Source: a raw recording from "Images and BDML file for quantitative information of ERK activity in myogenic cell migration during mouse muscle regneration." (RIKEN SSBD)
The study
The authors injure hindlimb muscle of live mice with cardiotoxin and film Pax7-lineage myogenic cells by two-photon microscopy, using either a nuclear ERK biosensor or the Fucci cell-cycle reporter. At 3 days after injury, mice were imaged before and after DMSO, a MEK inhibitor or a CDK inhibitor.

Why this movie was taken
It is one excerpt from the collection, made to follow migration and cell-cycle state in living muscle. It shows an R26Fucci2aR/Pax7-CreERT2 mouse 3 days after injury; no drug is recorded. The muscle is inferred to be tibialis anterior. Grey is mVenus-hGeminin, present in Pax7-lineage cells in S, G2 and M phases; G0/G1 cells and myofibres are unlabelled in this channel. Single panel, 57 µm square crop, 1.325 µm per original pixel, enlarged 8x. 48 frames, 5 min apart, 0 to 235 min, cut from a longer recording. The file name suggests drift correction, median filtering, background subtraction and maximum projection of 20 planes, so depth is lost. Bright nuclei may saturate. Frames 19 and 27 (90 and 130 min) have one-frame signal dropouts, probably artefacts.

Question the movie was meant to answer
How do geminin-reporter-positive myogenic cells behave over about 4 h in regenerating muscle, in position, shape and reporter signal?

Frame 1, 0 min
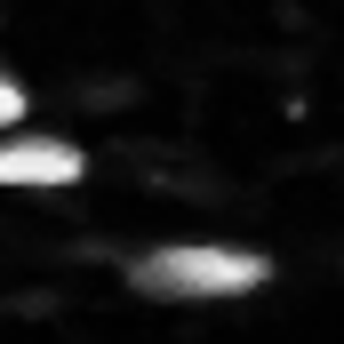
Three days after cardiotoxin destroys the myofibres, muscle repair depends on the descendants of Pax7-positive satellite cells. In regenerating muscle generally, these progenitors leave quiescence, proliferate and migrate, often along the basement-membrane sleeves left by dead fibres, before they differentiate and fuse. The reporter follows the cycling part of this population: mVenus-hGeminin builds up in the nucleus once APC/C-Cdh1 is switched off around S-phase entry, persists through G2, and is degraded as cells leave mitosis. The movie asks whether such cells move, change shape or divide over about four hours.

At the start, at least three strongly geminin-positive cells are in S, G2 or M, two of them cut off by the crop edge. The one fully in view has an elongated signal about 24 µm long and 9 µm wide, roughly parallel to its neighbour, which suggests that both are aligned along a shared tissue axis, probably that of the fibres. Its uneven brightness and length could mean one stretched nucleus or two overlapping in the projection. None shows a clear mitotic figure, so S or G2 is likelier, though the reporter cannot separate them. The faint patches may be weakly expressing or out-of-focus cells, or autofluorescence. Unlabelled space is not empty: G0/G1 progenitors, fibres and immune cells are invisible here.

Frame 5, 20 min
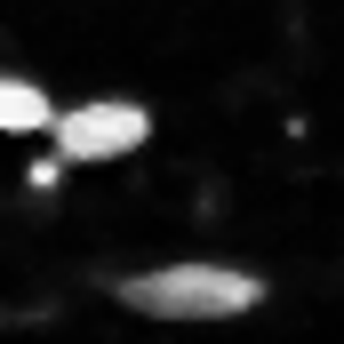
One geminin-positive cell at the crop edge migrates while its neighbour stays put. Its nucleus first widens and bends with little forward progress, then its front advances about 10 µm between 10 and 20 min, ending as a compact oval beside the upper edge cell, which also moves in, by about 4 µm. The fully visible cell and a small dim spot both shift about 3 µm the same way, probably residual tissue drift, so the migrating cell's sideways turn against that shift is real.

The bend and sudden release suggest a nucleus being pulled past an obstacle, perhaps matrix or a fibre remnant. Actomyosin commonly drives such squeezing, but is unseen here. A bright body about 5 µm across trails behind on a faint strand: possibly a nuclear lobe or shed fragment, or another cell coming into view. The migrating nucleus stays strongly geminin-positive, which argues against mitotic exit; this cell moves while in S or G2. Its turn also weakens the earlier suggestion of one shared axis.

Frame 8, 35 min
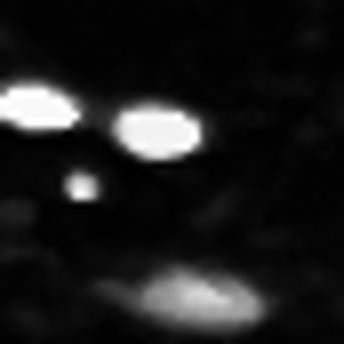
The migrating geminin-positive cell keeps travelling, now along the long axis of the stationary lower cell. Its nucleus advances about 9 µm in 15 minutes; the faint background texture shifts about 2 µm the same way, so roughly 7 µm, or 27 µm/h, is true migration. This heading partly restores the shared tissue axis that the earlier turn seemed to weaken. The nucleus stays a compact oval about 15 µm long, as if past the tight spot.

The upper edge cell also advances, by about 3 µm once the shared shift is removed, its pointed nucleus trailing by a roughly constant gap after 25 min. The two may be using the same track, perhaps a fibre remnant, although following by contact cannot be excluded.

The small bright body loses its visible strand by 25 min yet moves about 4 µm relative to the tissue in the same general direction. That argues against a fragment dropped in place; it may be nuclear material carried in the cell's rear, or part of another moving cell. Neither migrating nucleus shows division or reporter loss, but saturation hides any rise in geminin.

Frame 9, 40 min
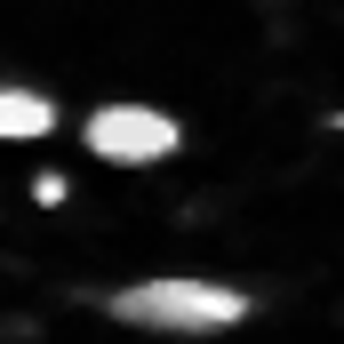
The migrating geminin-positive cell makes little or no progress along its track in this interval. Both leading nuclei, the small bright body and the faint background texture all shift back by about 4-5 µm, and the lower cell by about 3 µm, so the tissue or its registration moved rather than the cells; the smaller shift of the lower cell suggests that it lies at a different depth. Relative to the background texture, the leader holds its place to within a fraction of a micrometre, and its gap to the upper edge cell is nearly unchanged. Five minutes is too short to tell a pause from slow migration.

The lower cell's signal lengthens by about 2 µm and narrows slightly, with its brightest part now toward the front end. It may be stretching along the tissue axis, but a tilt or a second overlapping nucleus moving in depth would look similar.

The tapered signal at the edge ahead of the leader is probably the small dim spot followed since the start, which left the crop at 35 min and has been brought back by the shift, rather than a new cycling cell. Strong geminin signal and intact nuclei still give no sign of mitosis.

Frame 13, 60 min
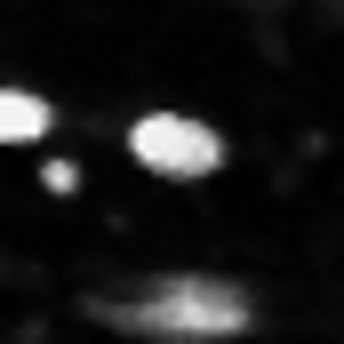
The leading geminin-positive cell resumes steady migration along its track, advancing about 7 µm in 20 minutes (roughly 22 µm/h), so its apparent halt at 40 min was brief. Its nucleus stays compact and strongly reporter-positive, consistent with migration in S or G2. The upper edge cell jitters without net progress, and the gap widens from about 5 to 13 µm: following by contact now looks unlikely, though a shared track remains possible. The small bright body also falls behind by more than 5 µm, arguing against nuclear material carried close in the leader's rear.

The lower cell's front barely moves. Its peak geminin signal drops by about a third at 50 min and mostly recovers by 55-60 min, while its summed signal changes by only about 20%; that fits tilt, depth change or motion during imaging better than degradation. At 60 min its outline becomes irregular and the faint tapered tail behind it, present since the start and probably its trailing process, is more obvious. There is no mitotic figure. The signal ahead is again a faint spot, too dim to call a cycling cell.

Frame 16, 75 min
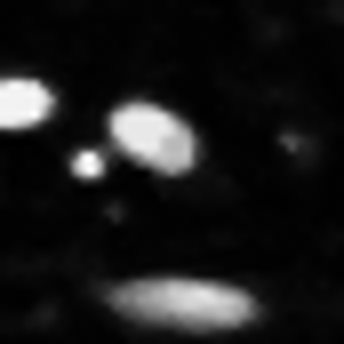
The leading geminin-positive cell stops advancing and reorients. Its nucleus swings from about 15° to 30° off the tissue axis by 70 min while staying compact and strongly labelled, so the cell is probably turning or probing around an obstacle while still in S or G2. It also slips back about 4 µm; the wider background moves less than 1 µm, so about 3 µm looks like a real retreat, although the faint spot ahead moves similarly and a local strain of the tissue is possible. The upper edge cell makes little net progress.

The small bright body moves the opposite way, about 5 µm toward the leader and mostly within the first 10 minutes, and brightens. By 75 min a faint bridge seems to link them. It could be a moving cell process or fragment, a nuclear lobe being drawn in, or part of another cell rising into view; projection overlap could mimic contact.

The lower cell dims once more at 65 min, then regains a smooth, elongated nucleus and its reporter signal by 70-75 min. Such rapid reversals argue against envelope breakdown or geminin degradation, and favour tilt, depth change or motion during imaging.

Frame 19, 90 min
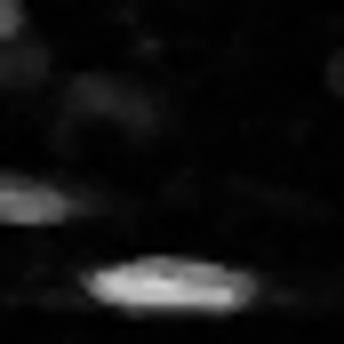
Until 85 min the leading geminin-positive cell backs up slowly rather than simply waiting. Its compact nucleus holds its turned angle of about 30° and slips back another 2 µm or so relative to the background and to the lower cell, continuing the retreat that began after 60 min. Perhaps the cell is withdrawing from an obstacle or changing course in S or G2. The upper edge cell moves the other way, and about half of its apparent 3 µm advance is drift, so the gap closes to about 6 µm partly because the leader comes back toward it. The small bright body retreats with the leader and keeps a nearly constant distance from it, which favours an association, though the faint bridge is too inconsistent to prove a physical link.

The near-disappearance of both upper nuclei and the small body at 90 min is probably a sudden depth or tissue shift, not geminin degradation. APC/C would not be expected to clear the reporter from separate cells in step within five minutes, and an elongated signal newly appears at the edge meanwhile. The lower cell remains strongly labelled, with horizontal streaks that suggest movement during scanning; it may lie at a different depth. This frame therefore cannot establish mitotic exit or true migration.

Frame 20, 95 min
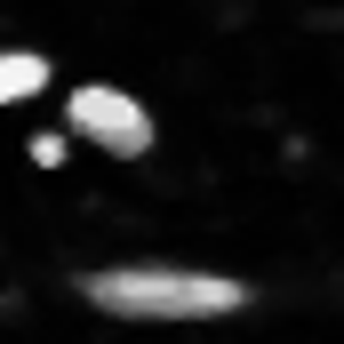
The geminin-positive cells are still in S, G2 or early M, and the loss at 90 min was not a cell-cycle event. Both upper nuclei and the small body return together within five minutes at full brightness, far too fast for degraded geminin to be resynthesised. The elongated signal at the edge disappears at the same time, so it probably belonged to another depth brought briefly into the imaged volume.

The leading cell has still not resumed forward migration. Its compact nucleus remains about 30° off the tissue axis, and compared with 85 min it lies about 1.5 µm further back relative to both the background and the lower cell, making a total retreat of about 6 µm since 60 min. The upper edge cell has closed to about 3 µm behind it, through its own small advance and the leader's retreat, although they could lie at different depths. The small body has moved back with the leader and keeps the same distance, so it behaves like something associated with that cell even though a dark gap separates them.

The lower cell's reporter shows two brighter zones inside one continuous, elongated outline. This could be uneven nuclear content, two overlapping nuclei or residual motion; it is not a convincing division. The leader's straight-edged dimmer part is likewise probably motion during scanning rather than local reporter loss.

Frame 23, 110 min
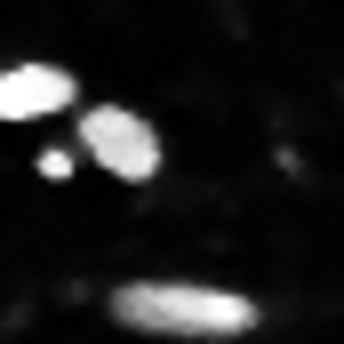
The leading geminin-positive cell has stopped backing up and turns further in place: its compact nucleus swings from about 30° to 40° off the tissue axis, mostly after 100 min, and it has now made no forward progress for at least 35 minutes. Its apparent sideways movement of about 4 µm comes mostly late in the interval and is largely shared by the small body, the lower cell and the background, so tissue drift explains most of it.

The upper edge cell closes in by about 2-3 µm relative to the leader, leaving only about 2 µm between their nuclei. Their unlabelled cytoplasm could already touch, if they share a depth, so the follower may simply be catching up with a stalled cell. The small body stays beside the leader at a steady distance of 11-12 µm between centres, with faint signal again between them; this favours an association but is too weak to prove a link.

The leader's dim part recovers within five minutes, confirming an artefact. The lower cell's two bright zones give way to one near its front, weakening the two-nuclei reading. No nucleus divides or loses geminin.

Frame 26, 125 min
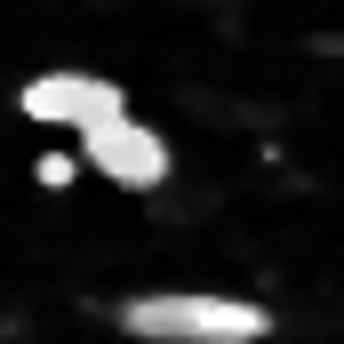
The upper geminin-positive cell catches up with the stalled leader, and their nuclei now overlap or abut. Its front advances about 8 µm, mostly in the first five minutes, while the leader and lower cell shift only about 2-2.5 µm, largely drift. The rear also moves in, bringing the whole nucleus, about 17 µm long, into view, so it is travelling rather than only stretching.

Its front bends toward the leader by 115 min, then broadens behind a persistent notch. The nucleus is probably deforming against the leader or around the same obstacle, although the projection could superimpose cells at different depths. The joined outline comes from two separately tracked nuclei, so it is neither a division nor evidence of cell fusion; both still carry S/G2/M-phase reporter.

The leader has largely stopped turning, and its pause now approaches 50 minutes. The small body stays behind as the upper cell passes, arguing against attachment to that cell. The lower cell dims at 115 min but recovers, so its geminin is not being degraded.

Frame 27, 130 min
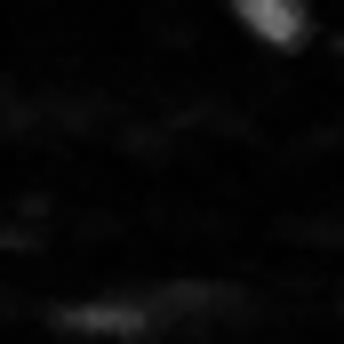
The geminin-positive cells have most likely left the imaged volume for a moment, as at 90 min, rather than left the cycle. Both upper nuclei and the small body disappear together within five minutes, whereas APC/C-driven degradation would have to strike separate cells in step. No condensed or dividing figure precedes the loss, and a different, brighter nucleus-like signal, tilted against the tissue axis, appears at the upper edge. That favours a sudden depth or lateral tissue shift, perhaps a muscle twitch or breathing movement, which drift correction cannot fully undo.

This time the lower cell is affected too. Only a faint streak with an arched extension remains in its region, about 15 µm behind its former centre, and it may be another structure altogether. The shift was therefore probably larger than at 90 min, or included sideways movement.

This frame says nothing about whether the leader remains stalled or the upper cell is still against it; their return would be the test.

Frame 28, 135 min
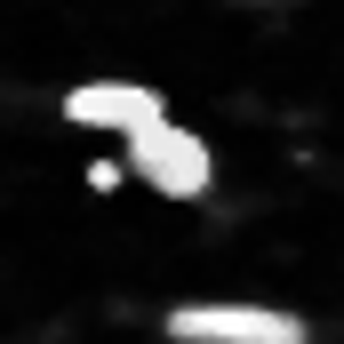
The geminin-positive cells are still in S, G2 or early M: both upper nuclei, the small body and the lower cell return together at full brightness within five minutes, far too fast for degraded reporter to be rebuilt. The bright nucleus at the upper edge and the arched streak vanish at the same time. This passes the test set at 130 min and supports a brief tissue or depth shift; the streak was probably not the lower cell.

The follower is still against, or superimposed on, the leader. Its rear lies along the tissue axis while its front bends by roughly 45° into the tilted leader, consistent with a nucleus deforming as it follows a turn or presses on a stalled neighbour. No boundary separates the two in the saturated signal, so contact remains unproven, and their separate histories rule out reading the joined outline as division.

The small body remains separate behind a narrow gap, again showing no firm link.

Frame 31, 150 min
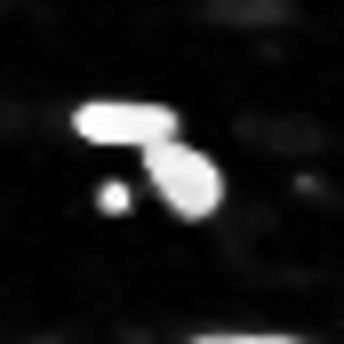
The two upper geminin-positive nuclei now separate into distinct shapes, while both cells stay stalled against each other. The follower's front loses its bend, mostly between 140 and 150 min, leaving a straight nucleus about 17 µm long on the tissue axis. The leader remains tilted at roughly 50°, its tapered rear meeting the follower's front at a narrowed neck. Each nucleus is close to its earlier length, so the bent segment I assigned to the follower at 135 min may partly have been the leader's rear overlapping it. Relaxation of a compressed follower is also possible.

Both nuclei, the small body and the lower cell shift about 3-5 µm the same way, so this is mainly drift, which also carries the lower cell partly out of the crop. The leader's pause is now about 75 minutes. Perhaps matrix or a fibre remnant holds both cells, or contact restrains them. Neither nucleus loses reporter or shows mitosis, and the small body keeps its place beside the leader without a clear link.

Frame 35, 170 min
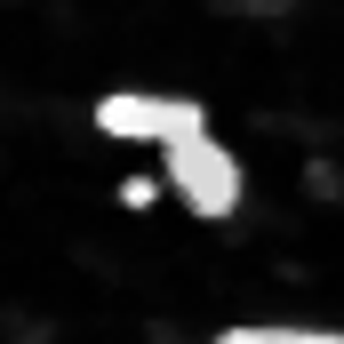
The two upper geminin-positive cells remain stalled together, and the leader has now made no clear forward progress for almost 100 minutes. Both nuclei, the small body and the visible end of the lower cell all end about 2.5-4 µm further along the tissue axis, and the background texture accounts for about 2 µm of that, leaving at most about 2 µm of true movement.

The steps are staggered, however. The follower closes on the leader by about 2 µm in the first five minutes, filling the narrowed neck. Between 160 and 165 min the leader and small body shift forward together, but the background and lower cell move by much the same amount, so that step is drift and says nothing about a link between them. The follower's rear moves less than the rest, and the constriction partly returns. This could be brief jostling at a contact, or local tissue strain, since each step is under two original pixels.

The flat, dim interior of the leader, spreading into the follower at 160 min and largely withdrawing by 165, is probably clipping or processing rather than geminin degradation. Two nuclear shapes remain recognisable, giving no evidence of mitosis or mitotic exit.

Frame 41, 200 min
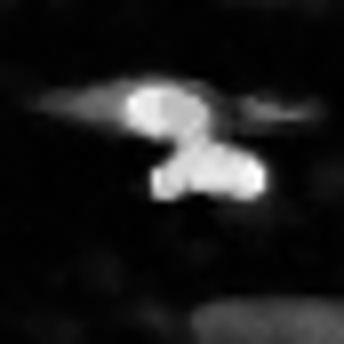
The leading geminin-positive cell is swinging back onto the tissue axis. Its nuclear tilt falls from about 50° to 15-20°, mostly from 175-180 min onward, and its front gains about 4 µm while the follower's front makes little net progress. This may be the end of its long pause, though drift contributes.

The small body is joined to the leader by a bridge that first appears at 180 min and widens to 200 min. A nuclear lobe or attached fragment, which I had discounted, becomes plausible again, although overlap in projection remains possible.

The follower is probably entering mitosis. Its nucleus shortens from about 17 to 13.5 µm after 190 min, and at 200 min reporter appears in a faint tapered halo behind the nucleus and in a thin streak on the same line ahead of it. In Fucci probes the geminin fragment carries a nuclear localisation signal (PMC10958192), so this looks like reporter leaking from a failing nuclear envelope and filling a bipolar cell almost 50 µm long. The nucleus is still bright, however, and another cell at a different depth could explain part of this single-frame pattern.

The lower cell shows the same kind of change earlier. Its peak signal falls by about a third at 175 min; at 180 min a dim, even signal extends about 40 µm along the axis, some 20 µm behind the former rear of the nucleus, and it stays dim and broad to 200 min. That fits geminin dispersing through the cell after nuclear-envelope breakdown. The crop hides most of the cell, so rounding or division cannot be seen.

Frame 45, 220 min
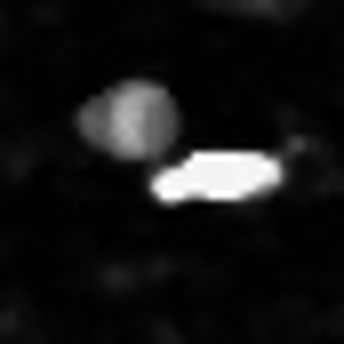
The follower is in mitosis, and the halo and probably the forward streak seen at 200 min were its own cytoplasm. Geminin fills a spindle-shaped body about 30 µm long by 205 min, and the separate bright nucleus is lost by 210 min, as expected after nuclear-envelope breakdown. The cell's summed signal stays nearly constant from 200 to 210 min while its brightest part dims, so the reporter is spreading rather than being destroyed. The cell then draws in its ends and rounds up to about 15 by 13 µm, losing its elongated migratory form. Its summed signal falls to about half by 220 min while the leader stays bright, suggesting that APC/C has begun destroying geminin, as in other cells around anaphase onset. A depth change could contribute, and its straight-edged central band is not reliable evidence of a metaphase plate. No daughters are visible.

The lower cell fades from 205 min and disappears by 210 min without a matching shift in its neighbours, about 30 minutes after its reporter spread out. It has probably followed the same course earlier, although its body lies mostly outside the crop.

The leader realigns, separates from the follower and stretches forward about 3 µm. The small body stays continuous with it, favouring a nuclear lobe.

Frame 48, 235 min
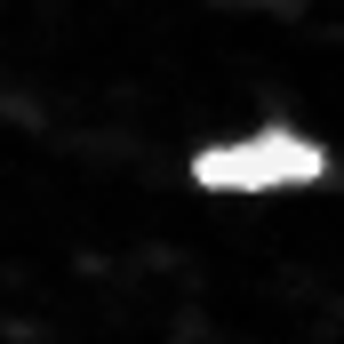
The follower completes mitosis: by 225 min its single rounded body is replaced by two dim daughters, each about 10 µm across and about 12 µm apart along the tissue axis. In cultured single fibres, about two thirds of first satellite-cell divisions also lie parallel to the fibre (PMC3157006). Their darker centres may be chromatin excluding the reporter. Cytokinesis is probably under way, though membranes are unseen. The daughters' geminin is almost gone by 230 min and undetectable by 235 min, while the nearby leader stays bright. That confirms the mitotic exit suspected at 220 min and fits APC/C-driven destruction, not signal dropout. The daughters presumably entered G1, where this channel can no longer follow them. The lower cell's earlier loss cannot be matched to daughters, because most of that cell lies outside the crop.

The leader resumes migration, its front and rear both advancing about 7 µm in 15 minutes (28 µm/h) while faint background patches show no matching shift. Its rear lobe merges into the nucleus, supporting a nuclear lobe. A side bulge stays nearly fixed in the tissue as the nucleus passes, perhaps where it deforms around an obstacle, or an overlapping structure. The leader thus migrates before mitotic exit, whereas the follower rounded up to divide.

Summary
After cardiotoxin injury, Pax7-lineage progenitors migrate and multiply to rebuild muscle. The reporter marks their S, G2 and M phases because APC/C destroys geminin at mitotic exit and in G1. Here, the leading cell squeezes into view in a fast step at 10-20 min (about 50 µm/h), then migrates along the tissue axis until about 60 min at roughly 20-30 µm/h with a brief halt near 40 min. It then turns about 30° by 70 min, backs up about 6 µm by 95 min, turns further to about 40° by 110 min, and stays stalled until about 175 min. A follower closes in, helped by the leader's retreat, reaching or overlapping it in projection by 125 min. From 175-180 min the leader swings back onto the axis, and it resumes migration at 220-235 min, still geminin-positive. The follower shortens after 190 min, spreads its reporter through a long cytoplasm at 200-210 min, rounds up, loses half its signal by 220 min, and forms two dim daughters at 225 min. Their geminin is undetectable by 235 min. The lower cell makes little progress, spreads its reporter at 175-180 min and fades by 210 min, probably also in mitosis. The joint losses at 90 and 130 min reversed within five minutes, so they were not cell-cycle events.

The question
The movie answers partly. Geminin-positive cells can migrate, pause, retreat and turn, with nuclei that bend, compact and stretch: the leader's movement at 10-60 min, its retreat to 95 min, its pause at 110 and 150 min, and its restart by 235 min show this. Reporter loss is clearest in the follower, where dispersal at constant total signal, rounding, loss of signal and two daughters follow in order at 200-235 min while the leader stays bright. The lower cell shows dispersal and loss about 30 minutes apart, much like the follower, but its division is out of the crop. Three main cells in a small crop cannot give population rates, and G0/G1 cells are invisible, so migration cannot be compared across phases. Drift that differs with depth, projection and saturation limit small movements, contact and gradual geminin changes.

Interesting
1. The follower advances about 8 µm at 110-125 min but begins to disperse its nuclear reporter only about 75 min later. Progenitors may stop migrating in late G2, or the stalled leader may simply have blocked it. The sequence is fairly certain, the cause is not. Many tracks aligned to envelope breakdown, with and without neighbours, would separate these.

2. The leader reorients from 175-180 min, before the follower's clear mitotic changes, and separates from it as it rounds. Rounding may release a contact, but the earlier turn suggests the leader freed itself. Confidence is low. Membrane and matrix labels in three dimensions, plus ablation of a follower, would test this.

3. The small body draws in toward the leader at 60-75 min, keeps a steady 11-12 µm between centres while the leader retreats and stalls, joins it by a widening bridge at 180-200 min, and merges by 235 min. It may be a nuclear lobe deformed in tight matrix, with possible risk of envelope damage. Confidence is moderate because of projection. Histone and lamin labels in full z-stacks would show whether it contains continuous chromatin.

